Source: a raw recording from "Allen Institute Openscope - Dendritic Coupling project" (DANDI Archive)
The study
Two-photon imaging of two depths at once in visual cortex of awake, head-fixed mice free to run on a wheel. It asks whether coupling between apical dendrites and cell bodies depends on how well visual input matches predictions. Mice were habituated to Gabor sequences and natural movies, whose patterns were violated in later sessions.

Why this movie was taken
One of many recordings, not selected for its content; it has regular Gabor sequences without violations. Male mouse 635489 (Cux2-CreERT2;Camk2a-tTA;Ai93, 146 days old), primary visual cortex. GCaMP6f in layer 2/3 pyramidal neurons brightens as calcium rises with activity. Left: nominal depth 44 µm, aimed at apical dendrites, possibly including upper somata. Right: 164 µm, aimed at cell bodies. Bright cells may ghost at the same spot in the other panel. Blank screen 0-9.8 s, then 'fixed' Gabor block to 50.2 s: four 0.3 s images and a 0.3 s blank, repeating every 1.5 s. Running was about 1-4 cm/s until 12.5 s, then near zero. Motion-corrected and denoised by the authors; three 9.5 Hz frames averaged (about 0.32 s per frame), blurring single-image timing. Contrast is fixed but separate per panel; gamma 0.7. Scale not recorded; orientation may be rotated or mirrored.

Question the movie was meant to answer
How does activity at each depth behave during blank screen and regular Gabor sequences, and how are the two depths related?

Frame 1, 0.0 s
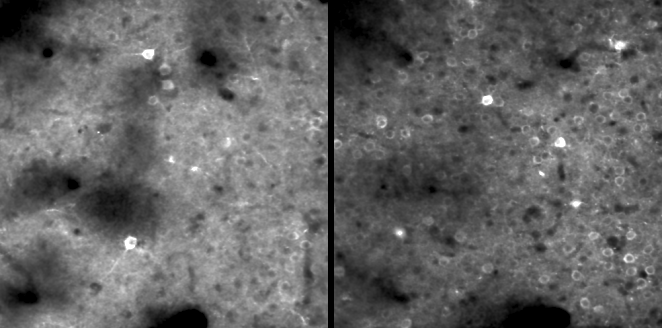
Layer 2/3 pyramidal neurons in primary visual cortex fill both planes. Their cell bodies lie mainly in the deeper one, and they send apical dendrites up toward the pia, where tufts are known to receive much long-range and feedback input while basal dendrites receive more local and feedforward drive. Spikes and dendritic events admit calcium, which GCaMP6f reports with a decay of hundreds of milliseconds. The recording asks how the two compartments behave as a blank screen gives way to a predictable Gabor sequence.

For now the screen is blank and the mouse is walking slowly, so any activity is spontaneous or tied to behavioural state. In the deep plane, many somata appear as dim rings because the indicator is largely excluded from their nuclei; a few are much brighter. The shallow plane is mostly a haze of fine dendrites and axons, with short dendritic segments and some somata, one extending a thin process, so it is not purely dendritic. Blood vessels, which lack indicator, leave dark gaps and probably shade tissue below. The superficial soma-like signals at the positions of two of the brightest deep cells may be ghosts. One frame cannot separate firing from high baseline calcium or strong expression, especially in cells with filled nuclei.

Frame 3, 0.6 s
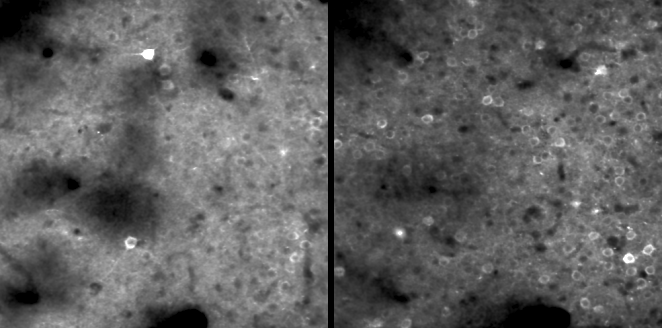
Spontaneous firing in layer 2/3 changes hands quickly from cell to cell, although the screen is blank. In the deep plane, two of the brightest somata fade over about 0.6 s toward ordinary rings with dark nuclei, so their earlier brightness was largely a calcium transient, not strong expression or a filled nucleus. As they clear calcium, two other somata brighten by 0.3 s: one far across the field fades at once, while the other stays bright and is joined by a close neighbour at 0.6 s. This could be shared input or coincidence. One compact deep cell barely changes, which fits high baseline calcium or expression.

The faint shallow copies of the two fading somata weaken with them, supporting the ghost reading. Other superficial signals lack such deep partners: one soma brightens further, while another dims together with its thin process, as expected if the two share a decaying calcium signal. Two small dendrite-like spots also fade and a different one appears. A compact deep site a little farther along their line dims in step with them, but whether these signals belong to one neuron is unknown, so coupling cannot yet be judged.

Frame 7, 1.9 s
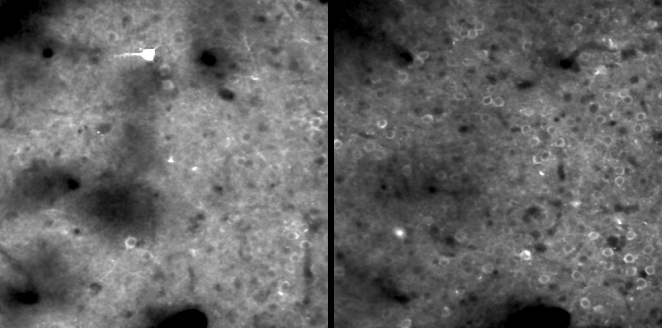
Spontaneous activity keeps passing between small sets of layer 2/3 neurons, and at 1.9 s the background haze brightens with them. The haze, which pools unresolved dendrites and axons, rises by roughly a tenth over 1 s across the whole shallow plane and less in the deep plane, so a brief wider recruitment accompanies the sparse somatic events. In the deep plane, the two neighbouring somata active at 0.6 s dim together, mostly within 0.3 s, which fits a shared brief burst. At 1.3 s two other deep sites jump and then fade over about 0.6 s, the fast rise and slower decay expected of GCaMP6f; another soma turns on at 1.9 s. The compact deep cell stays unchanged.

The superficial soma with the thin process dips at 0.9 s, then returns to display saturation. Its process lights up progressively farther out, probably because renewed spiking loads both compartments with calcium; the process is not growing. The other shallow soma with a process fades. The two small dendrite-like spots that were bright at 0 s flare again at 1.9 s, and the compact deep site along their line flares with them. Such repeated pairing could mean one neuron with branches at both depths, or two driven together. One shallow flash at 1.3 s coincides with a deep one at the same spot, so it may be a ghost.

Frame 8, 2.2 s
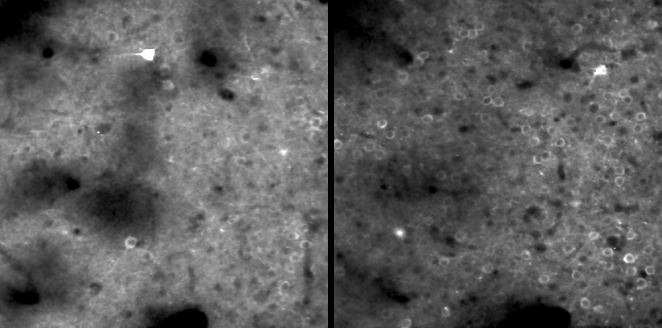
Spontaneous activity moves again under the blank screen, and the brief brightening of the background haze is already over. In the deep plane, a site beside a vessel that had been bright at 0.6 s goes from faint and streaky back to among the brightest, mostly within about 0.3 s, a sharp calcium entry probably driven by a second spike burst. Its irregular outline could be a soma with proximal dendrites or adjoining cells. A weaker shallow signal at the same spot rises with it and may be its ghost, so it is not evidence of coupling. Another deep soma falls back toward a dim ring, while a third brightens modestly.

In the superficial plane, the saturated soma stays bright but the outer part of its process dims. Thin processes can clear calcium faster because of their high surface-to-volume ratio, although saturation may hide a parallel somatic decline. The two small dendrite-like spots fade together with the compact deep site on their line, and another shallow spot appears farther away with no bright deep counterpart. That one could be a local dendritic event or a branch of a neuron whose soma is not imaged.

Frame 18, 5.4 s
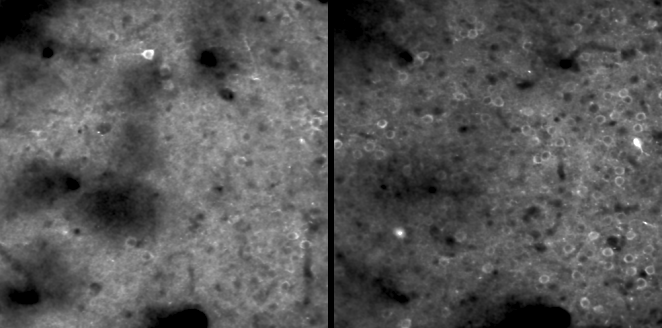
Spontaneous firing brings a small group of deep layer 2/3 neurons together under the blank screen, apparently for the second time. By 2.8 s four widely spaced deep somata are bright together, filled enough to hide or nearly hide their nuclei, which fits near-simultaneous spike bursts. The same four were all active in the first 0.6 s, two at the start and the others about 0.3 s later. Two joint episodes make shared recurrent or state-related input more likely than one would, though they do not prove an ensemble. Three fade markedly by 3.8 s; the fourth stays saturated until then and approaches baseline by 4.7 s, suggesting a larger or longer burst.

All four have weaker shallow copies at the same positions that fade with them, most simply ghosts. The superficial soma with the process declines toward a ring, its process dimming too, but partly rebrightens at 4.7-5.0 s. Around then two shallow dendrite-like segments flare together. Neither has a deep match at its own position, but a beaded deep process nearby lights up in step, so a shared parent neuron or shared input is possible. An irregular superficial soma also brightens weakly by 5.0 s, and a deep soma with a short process fires at 5.4 s.

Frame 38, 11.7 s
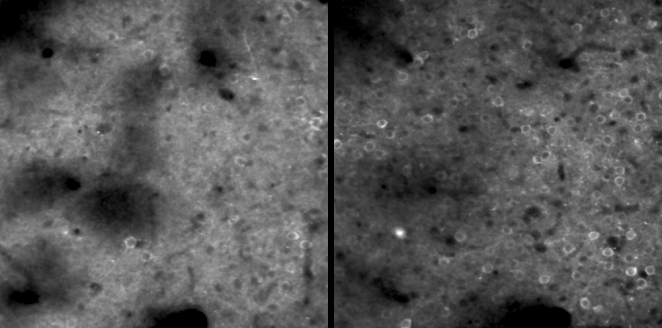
Layer 2/3 quietens before the Gabor block starts at 9.8 s, and stimulus onset does not reverse this. The background haze, pooling unresolved dendrites and axons in both planes, falls by roughly 15% between 0 and 8.5 s and is no higher just after onset, so neither plane shows a population surge. Before onset, the superficial soma with the process fires again: by 6.3 s calcium fills its soma to saturation and lights the process and short neighbouring dendrites. All fade together until only a faint ring remains by 9.5 s. The deep soma with the short process has largely cleared its calcium by 6.3 s, while a few other deep cells flare one after another and fade by about 8.2 s. A beaded deep process lights again at 6.6 s, this time without the shallow segments that flared with it at 4.7 s.

After onset, one deep soma brightens by 10.7 s and is fading by 11.7 s. A superficial soma, a faint ring at 9.5 s, begins to brighten around 9.8-10.1 s, peaks at 10.4 s and again at 11.4 s, then fades. Both may be driven by Gabors, but each also could be spontaneous. Tuned, sparse responses, or habituation to the familiar sequence, could explain the muted onset. A thin shallow dendrite near a vessel stays steadily bright, probably reflecting baseline calcium or expression.

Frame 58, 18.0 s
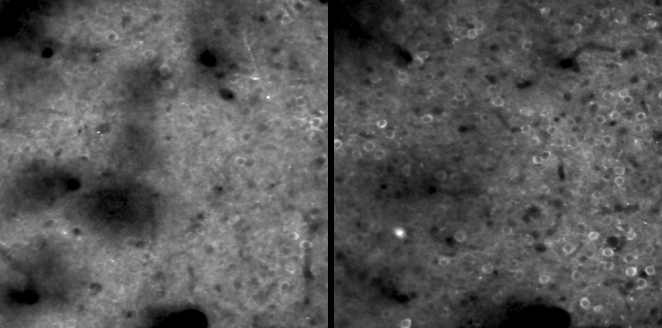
Layer 2/3 activity stays sparse as the familiar Gabor sequence repeats and the mouse stops walking, and neither plane shows a sustained population rise or fall. The strongest event is in one deep soma at the field edge: calcium climbs from a dim ring at 12.6 s to saturation by 13.9 s, holds for more than a second, then falls sharply by 15.8 s. That suggests a prolonged or repeated spike burst, possibly Gabor-driven, but there is no matching response on every 1.5 s cycle. The shallow signal at its position rises and falls with it and is most simply a ghost. A short dendrite-like segment beside that copy also lights up in step, however, and the deep plane stays dark at that spot. This segment is therefore probably genuinely superficial, perhaps a branch of the same neuron or of one driven with it.

The superficial soma that brightened around onset has already cleared most of its calcium by 12.6 s. Another shallow dendrite-like spot flares at 14.8 s, weakens, then brightens again at 18.0 s without a bright deep counterpart. Recurrence at one site fits repeated local calcium entry or activity in an unidentified neuron's branch. Brief deep flashes at 14.8 and 15.8 s occur elsewhere. Coupling between the planes is possible for the edge cell but remains unproven.

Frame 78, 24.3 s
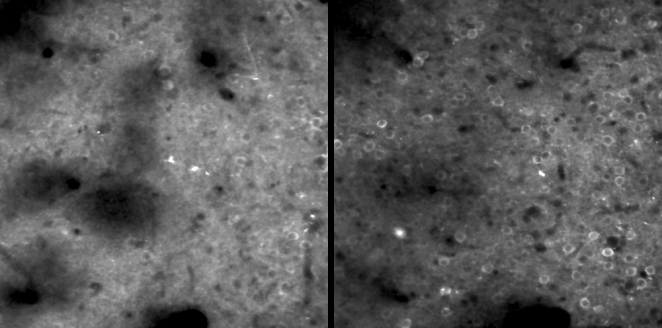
Layer 2/3 stays nearly silent until about 22 s, apart from tiny flashes, then a cluster of calcium events appears in both planes. In the deep plane, one soma flares at 22.9-23.3 s, a neighbour beyond it takes over and is still partly bright at 24.3 s, and a pair of sites elsewhere has just lit up.

Superficially, three aligned patches and several smaller spots near the field edge flare between 23.3 and 24.3 s. The two larger patches are those that were bright at 0 and 1.9 s under the blank screen, so the Gabors are not needed to activate them. They have no deep match at their own positions and look genuinely superficial, probably segments of one dendrite loaded by a back-propagating burst or a dendritic spike. The smallest matches a stronger, compact deep signal at the same position and is most simply its ghost. That deep signal lies on the line of the row and has risen and fallen with it in all three episodes. One neuron with a branch at each depth would explain this, as would two neurons sharing input, and no connecting process is visible. It is the clearest candidate so far for activity shared across depths. Resting rings hold steady, arguing against tissue movement. The dendrite-like site active at 18.0 s brightens weakly again, supporting recurrent local activity.

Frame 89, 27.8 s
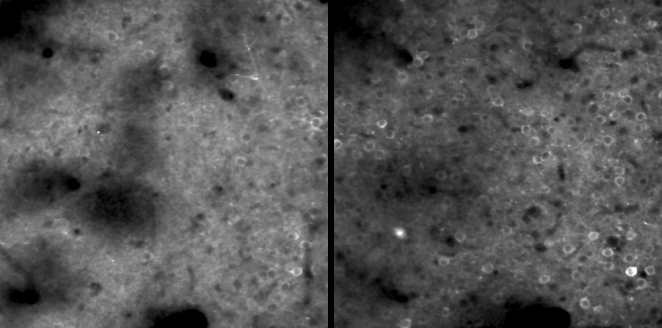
Layer 2/3 clears the calcium from its brief burst of activity, and sparse firing passes to one deep neuron. The three aligned superficial patches dim sharply together by 24.9 s and are nearly at background by 25.6 s, and the compact deep signal on their line decays over the same interval. This shared time course extends the match between the shallow row and that deep site, although the smallest patch may still be a ghost. The deep pair peaks at 24.6-24.9 s and decays within about a second, as expected of a short spike burst.

One deep soma then brightens by 25.9 s, peaks at 26.5 s, dips through 27.4 s and brightens again at 27.8 s, indicating renewed calcium entry rather than one decaying transient. It is the same soma that fired at about 11 s, soon after Gabor onset. Two rises roughly one Gabor cycle apart hint at stimulus drive but cannot establish it. Its shallow copy follows the dip and recovery at the same position, most simply as a ghost.

A deep dendrite-like process flashes at 26.5 s; the small shallow spot matching its bright end may also be bleed-through, so coupling remains unresolved.

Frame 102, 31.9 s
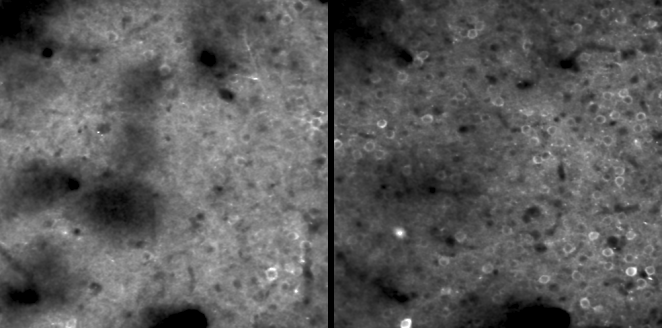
Sparse firing in layer 2/3 passes from one deep neuron to other cells while the Gabor sequence continues. The deep soma that was rising again saturates at 28.1 s, dips slightly and saturates again at 29.0 s, then clears calcium to a ring by 30.6 s. Its bursts so far, at 26.5, 28.1 and 29.0 s, are about 1.6 and 0.9 s apart, so only the first interval resembles one Gabor cycle; the next two cycles bring no comparable response, and it is only beginning to brighten again at 31.9 s. Its shallow copy dims with it, again favouring a ghost.

The deep soma at the field edge that burst at 13.9 s fires again, approaching saturation by 31.6 s, with a weak shallow copy. The short shallow segment beside that copy, which has no deep match, brightens with it for the second time. In contrast, a superficial soma brightens from a dim ring to a peak at 31.6 s with no bright deep partner beneath it, so it is probably genuine superficial firing. Its nucleus stays dark as the cytoplasm brightens, as expected of indicator excluded from the nucleus. Small shallow spots nearby light up at 31.9 s, perhaps dendrites, but nothing links them to this cell.

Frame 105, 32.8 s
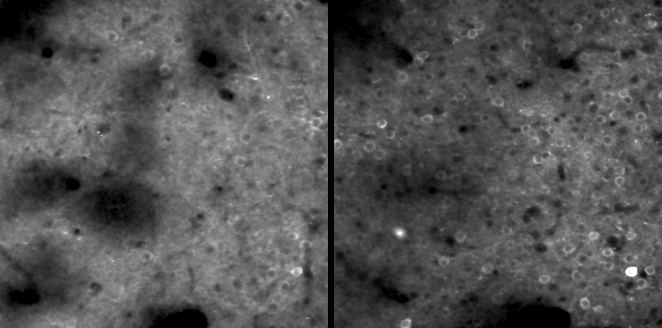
Layer 2/3 calcium clears from two cells as one deep neuron takes over, so firing remains sparse and unsynchronised. The superficial soma that was active at 31.9 s dims sharply by 32.2 s and is a faint ring by 32.5 s, consistent with a short burst. The small shallow spots near it fade over the same interval. Their shared decline makes a link to that cell somewhat more plausible, but no visible process joins them. The deep soma at the field edge also falls back to a ring, and its shallow copy fades with it.

The deep neuron taking over is the one that burst between 26.5 and 29.0 s. It climbs stepwise from a bright ring to near saturation by 32.5 s, and calcium signal fills its whole outline at 32.8 s. The stepwise rise suggests continued spiking, and its return after about 3 s of quiet shows one cell prone to repeated bursts rather than a new recruit. A shallow cell-like signal at the same position brightens in step, so most of that increase is probably a ghost. At 32.8 s, the shallow dendrite-like site active at 14.8 and 18.0 s brightens weakly again, and a separate row of deep spots lights up, perhaps dendrites of unidentified neurons.

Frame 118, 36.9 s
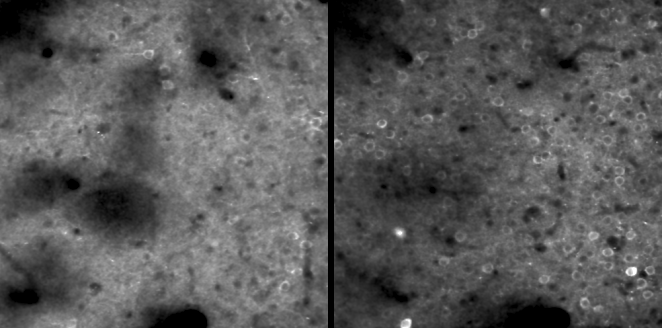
Layer 2/3 falls back to sparse firing, then several neurons in both planes become active close together. The saturated deep soma clears most of its calcium by 33.4 s and returns to a ring with a dark nucleus by 34.7 s, so its burst had ended; its shallow copy fades too, again favouring a ghost. Another deep soma flares only around 34.4-34.7 s and is back to a ring by 35.7 s. A third, the cell at the field edge that burst at 13.9 and 31.6 s, saturates at 36.0 s and is already clearing at 36.9 s. It has a matching shallow copy, and the short shallow segment beside the copy flares with it for the third time. With no deep signal at its own position, that segment is a plausible superficial branch linked to this cell.

At 36.9 s the first deep soma is bright again and another deep site lights up, while two neighbouring superficial somata begin to brighten, one with a thin process. Neither has a bright deep partner, so both are probably truly superficial, and calcium in the process suggests spiking that spreads into a dendrite. Shared input could explain this cluster, but nearby Gabor cycles brought no similar one, so stimulus drive remains unproven. The compact deep cell stays unchanged.

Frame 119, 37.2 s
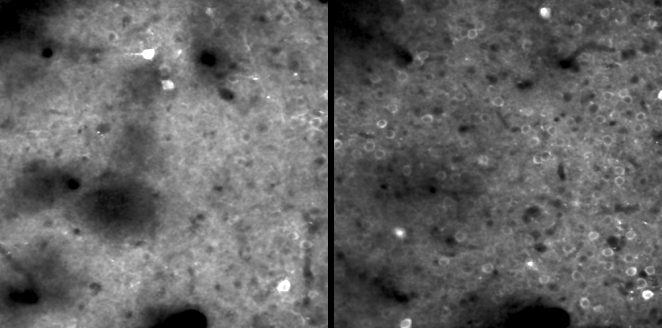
A surge of activity sweeps both depths within one 0.3 s step, the strongest population event of the Gabor block so far. The background haze of unresolved dendrites and axons jumps by roughly 15-20% in the shallow plane and somewhat less in the deep one. The rise is nearly field-wide but patchy, which argues against a change in laser or detector, and the mouse is not walking. Superficially, the soma with the thin process and its neighbour, both just starting to brighten at 36.9 s, rise sharply. The first saturates until its nucleus is hidden, and its process brightens most near the soma, as expected if spikes load the cell body and proximal dendrite together. A third, distant superficial soma goes from a ring to near saturation. None has a bright deep partner at its position, so all three are probably genuine upper layer 2/3 neurons. Two compact shallow spots also light up without deep partners, perhaps dendrites.

In the deep plane, four other sites brighten while two somata bright at 36.9 s dim, one abruptly to a ring. At least two of the rising cells have faint shallow copies, most simply ghosts.

Shared recurrent, neuromodulatory or visual input could recruit so much tissue at once. The haze was as high under the blank screen in the first 2 s, so the Gabors need not be the cause.

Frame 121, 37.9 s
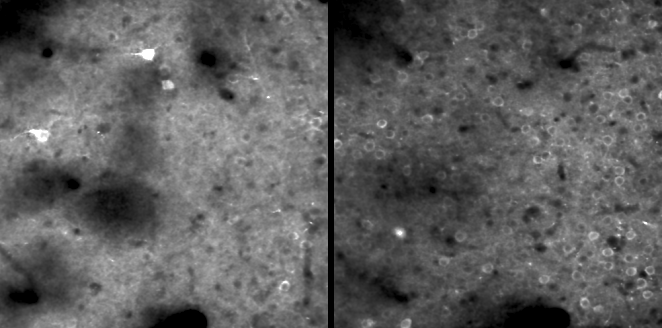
The surge breaks up, and another superficial neuron takes over while most of the others clear calcium. The background haze decays only slightly by 37.5 s and is about halfway down by 37.9 s, while the distant superficial soma has fallen toward a ring and several deep somata have dimmed or returned to near baseline. Display saturation may hide the start of this decay, making it look more abrupt than it was. The compact deep cell stays unchanged.

The neuron taking over goes from faint to saturated within about 0.3 s, with calcium filling its irregular soma and the process beside it. It had brightened only weakly around 5 s. No bright deep partner lies beneath it, so it is probably a genuine upper layer 2/3 cell firing a strong burst. The earlier superficial soma stays saturated and its process remains bright, suggesting continued spiking, while its neighbour fades only modestly.

A short shallow dendrite-like segment also lights up without a deep match at its own position. It is one of the two that flared at 4.7 s, and the beaded deep process that flared with it then is lit again now. One neuron spanning both depths or repeated shared input could explain this. A small shallow spot lying on the deep process may be bleed-through.

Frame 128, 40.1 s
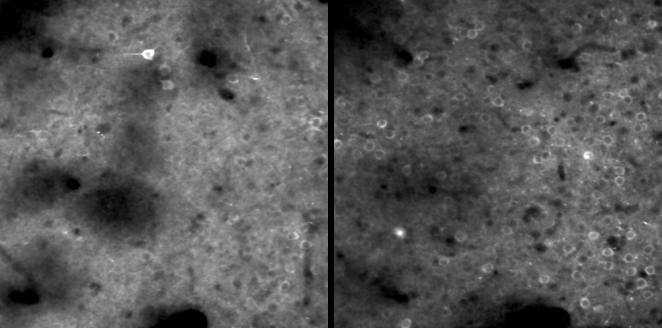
Two superficial layer 2/3 neurons clear calcium, then load it again together, so firing restarts rather than simply ending. The irregular soma falls from saturation to a faint outline by 38.5 s, and the soma with the process dims until its dark nucleus reappears. At 39.4 s the irregular cell brightens modestly while the other returns to saturation, its process brightening too, and the haze rises slightly with them. Both decay by 40.1 s, the irregular cell almost completely. This rebound means the second cell's spiking was not simply continuous, as I suggested at 37.9 s, but came in at least two bouts.

Between these bouts, at 38.5 s, both shallow dendrite-like segments of the 4.7 s event flare together, and the beaded deep process peaks with them. They decay together too. The recurring match across depths is suggestive, but the deep process also lit without the segments at 6.6 s, so the link is not fixed and no connection is visible.

In the deep plane, two somata at other positions flash at 39.4 s and fade by 39.8 s, fitting shared input that reaches both depths. The irregular cell's peaks lie about 1.5 s apart, one Gabor cycle, but a single repeat cannot establish stimulus drive. Another deep soma brightens at 40.1 s.

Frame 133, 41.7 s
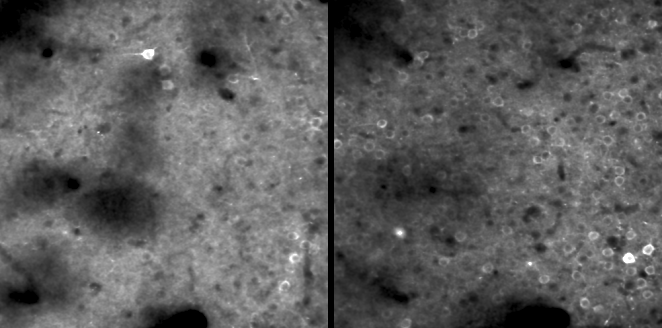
Firing passes through several short-lived groups of layer 2/3 neurons in little over a second. The deep soma bright at 40.1 s clears its calcium by 40.7 s, as a nearby soma and another at the field edge jump up. Thin, beaded processes elsewhere in the deep plane light up with them and mostly fade over about 0.6 s. They are probably dendrites loaded by a brief spike burst or dendritic event, but no bright parent soma is visible. Two small shallow spots brighten in step with these branches without a deep match at their own positions, so activity may be shared across depths here too.

At 41.7 s two neighbouring deep somata go from rings to very bright within about 0.3 s. They are the same pair that fired together at 0.6 s under the blank screen, which strengthens the case for shared input and shows it does not require the Gabors. The brighter one has a shallow match, most simply a ghost. A second superficial soma brightens without a bright deep partner, so it is probably genuinely active, as is one near a vessel that flares at 41.0 s. The superficial soma with the process dims by 41.3 s, then brightens again at 41.7 s, fitting another bout of spiking. Soma–dendrite coupling remains unresolved.

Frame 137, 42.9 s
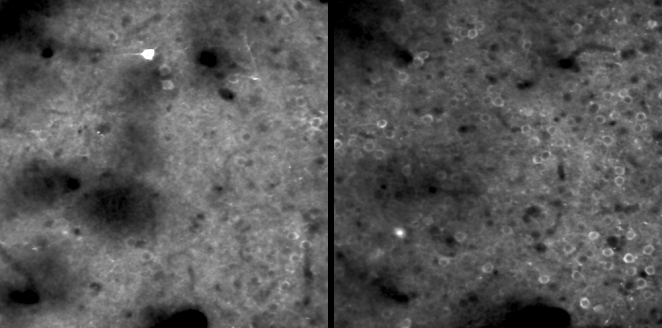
Layer 2/3 clears most of its latest burst, but one superficial neuron re-fires. The two neighbouring deep somata both saturate at 42.0 s, joined by a third nearby, then fall together by 42.3 s and are largely rings by 42.9 s. Their shared onset and fast decay fit a brief common input. The shallow match of the brightest fades with it, again favouring a ghost, while the nearby superficial soma without a bright deep partner also dims.

The superficial soma with the process instead climbs to full saturation and stays there through 42.9 s. Its process brightens most around 42.3-42.6 s, so residual calcium alone cannot explain the earlier signal; spiking probably resumed and persisted.

Elsewhere, shallow signals flare at 42.3-42.6 s and mostly fade by 42.9 s. One is the irregular superficial neuron, firing again but far more weakly than at 37.9 s. A separate short dendrite-like segment could be a local dendritic event; it lies near a diffuse deep glow, so bleed-through could also contribute. Two deep spots also brighten in staggered order and disappear by 42.6 s, without a visible parent soma.

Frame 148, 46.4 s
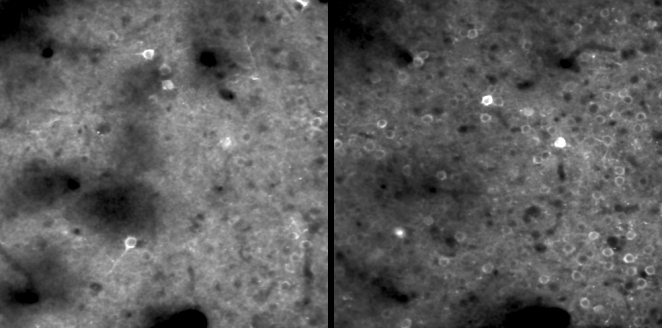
Layer 2/3 firing moves between individual neurons, then a familiar deep group begins to fire again by 46.4 s. The superficial soma whose burst lasted through 42.9 s clears enough calcium by 43.5 s to reveal its dark nucleus, dims further at 44.2 s, then brightens with its process at 45.4 s and stays moderately bright, probably from renewed spiking. In between, its superficial neighbour, active in the 37.2 s surge, saturates at 44.8 s and falls most of the way to baseline by 45.8 s. Their staggered timing argues against one input driving both equally.

The superficial neuron that was bright with a thin process at 0 s brightens again from 45.8 to 46.4 s, its process lighting up too. Only a dim ring lies beneath it, so this is probably genuine: soma and proximal branch share calcium within one plane, which says nothing about coupling between depths.

Deep, one of the two neighbours that fired at 41.7 s re-fires at 43.2-43.5 s and fades by 44.2 s. Two somata then go from rings to saturation between 45.8 and 46.4 s. They are two of the four that were bright together at 2.8 s, and the same two that led at 0 s, so a group seen under the blank screen may be re-forming during the Gabors. All three cells have weaker matching shallow signals, most simply ghosts.

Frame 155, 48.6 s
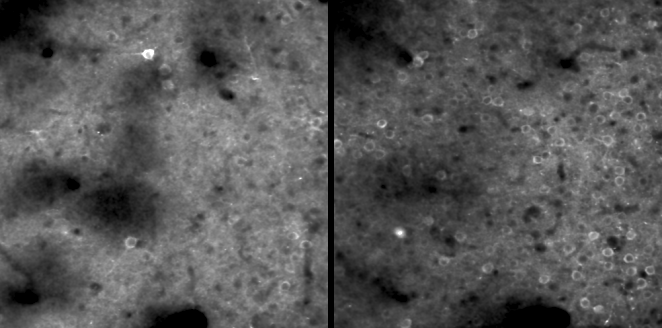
The deep group that was bright together at 2.8 s completes its return and then goes quiet, while superficial neurons resume firing. Two of its members saturated at 46.4 s; the other two peak at 46.7-47.0 s, so all four are active within about half a second, in the same order as at 0-0.6 s. All return to or near rings by 48.0 s. Three joint episodes, two under the blank screen and one during the Gabors, are hard to explain by chance and suggest a small ensemble with shared input. In other mice, such groups are known in spontaneous and evoked activity of this layer (PMC8376248). Their shallow matches come and go with them, most simply as ghosts.

Another deep neuron shows calcium in its soma and several proximal dendrites. The dendrites are clearly bright at 47.0 s, before the soma saturates at 47.3-47.6 s; they then dim sooner. Thin processes can load and clear calcium faster than a soma, so this order need not mean a dendritic spike came first. A weaker shallow signal at the same position rises and falls with it, so it is probably a ghost.

Superficially, the soma with the process dips at 47.3 s, then saturates by 48.3 s, its process brightening too, which suggests renewed spiking. The other superficial neuron fades to a ring. The irregular superficial neuron flares briefly at 48.3 s. The row of shallow patches and its compact deep site flicker weakly together at 48.0 s.

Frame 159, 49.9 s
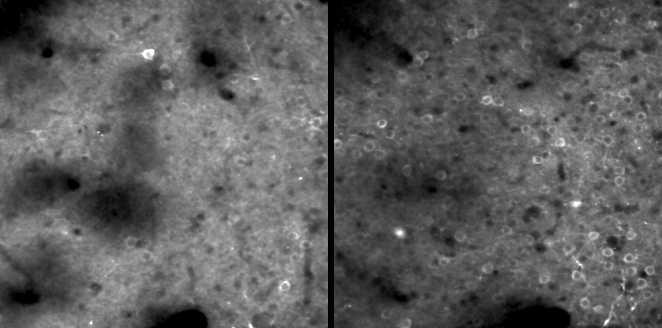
Layer 2/3 goes from a brief lull to another loose cluster of activity as the Gabor block nears its end. In the deep plane, several beaded dendrites near the field edge load with calcium: a faint segment at 48.9 s, several branches by 49.5 s and brighter still at 49.9 s. They are the branches that lit up at 40.7 s, and the two small shallow spots that brightened with them then do so again. The repeated rise suggests a back-propagating burst or dendritic events in one or more neurons, possibly reaching both depths, but no saturated parent soma is visible.

By 49.9 s several deep somata brighten modestly, and a compact deep site re-fires after flashing at 49.2 s and dimming. The distant superficial soma of the 37.2 s surge also jumps from a ring to much brighter. It lies almost above some of the active deep branches, which could be its descending dendrites, but at 40.7 s those branches lit up while this soma stayed dim, so coupling remains unproven.

The superficial soma with the process dims with its process through 49.5 s, then both brighten at 49.9 s, fitting another short bout of spiking. The other superficial neuron is close to a faint ring by 49.2 s.

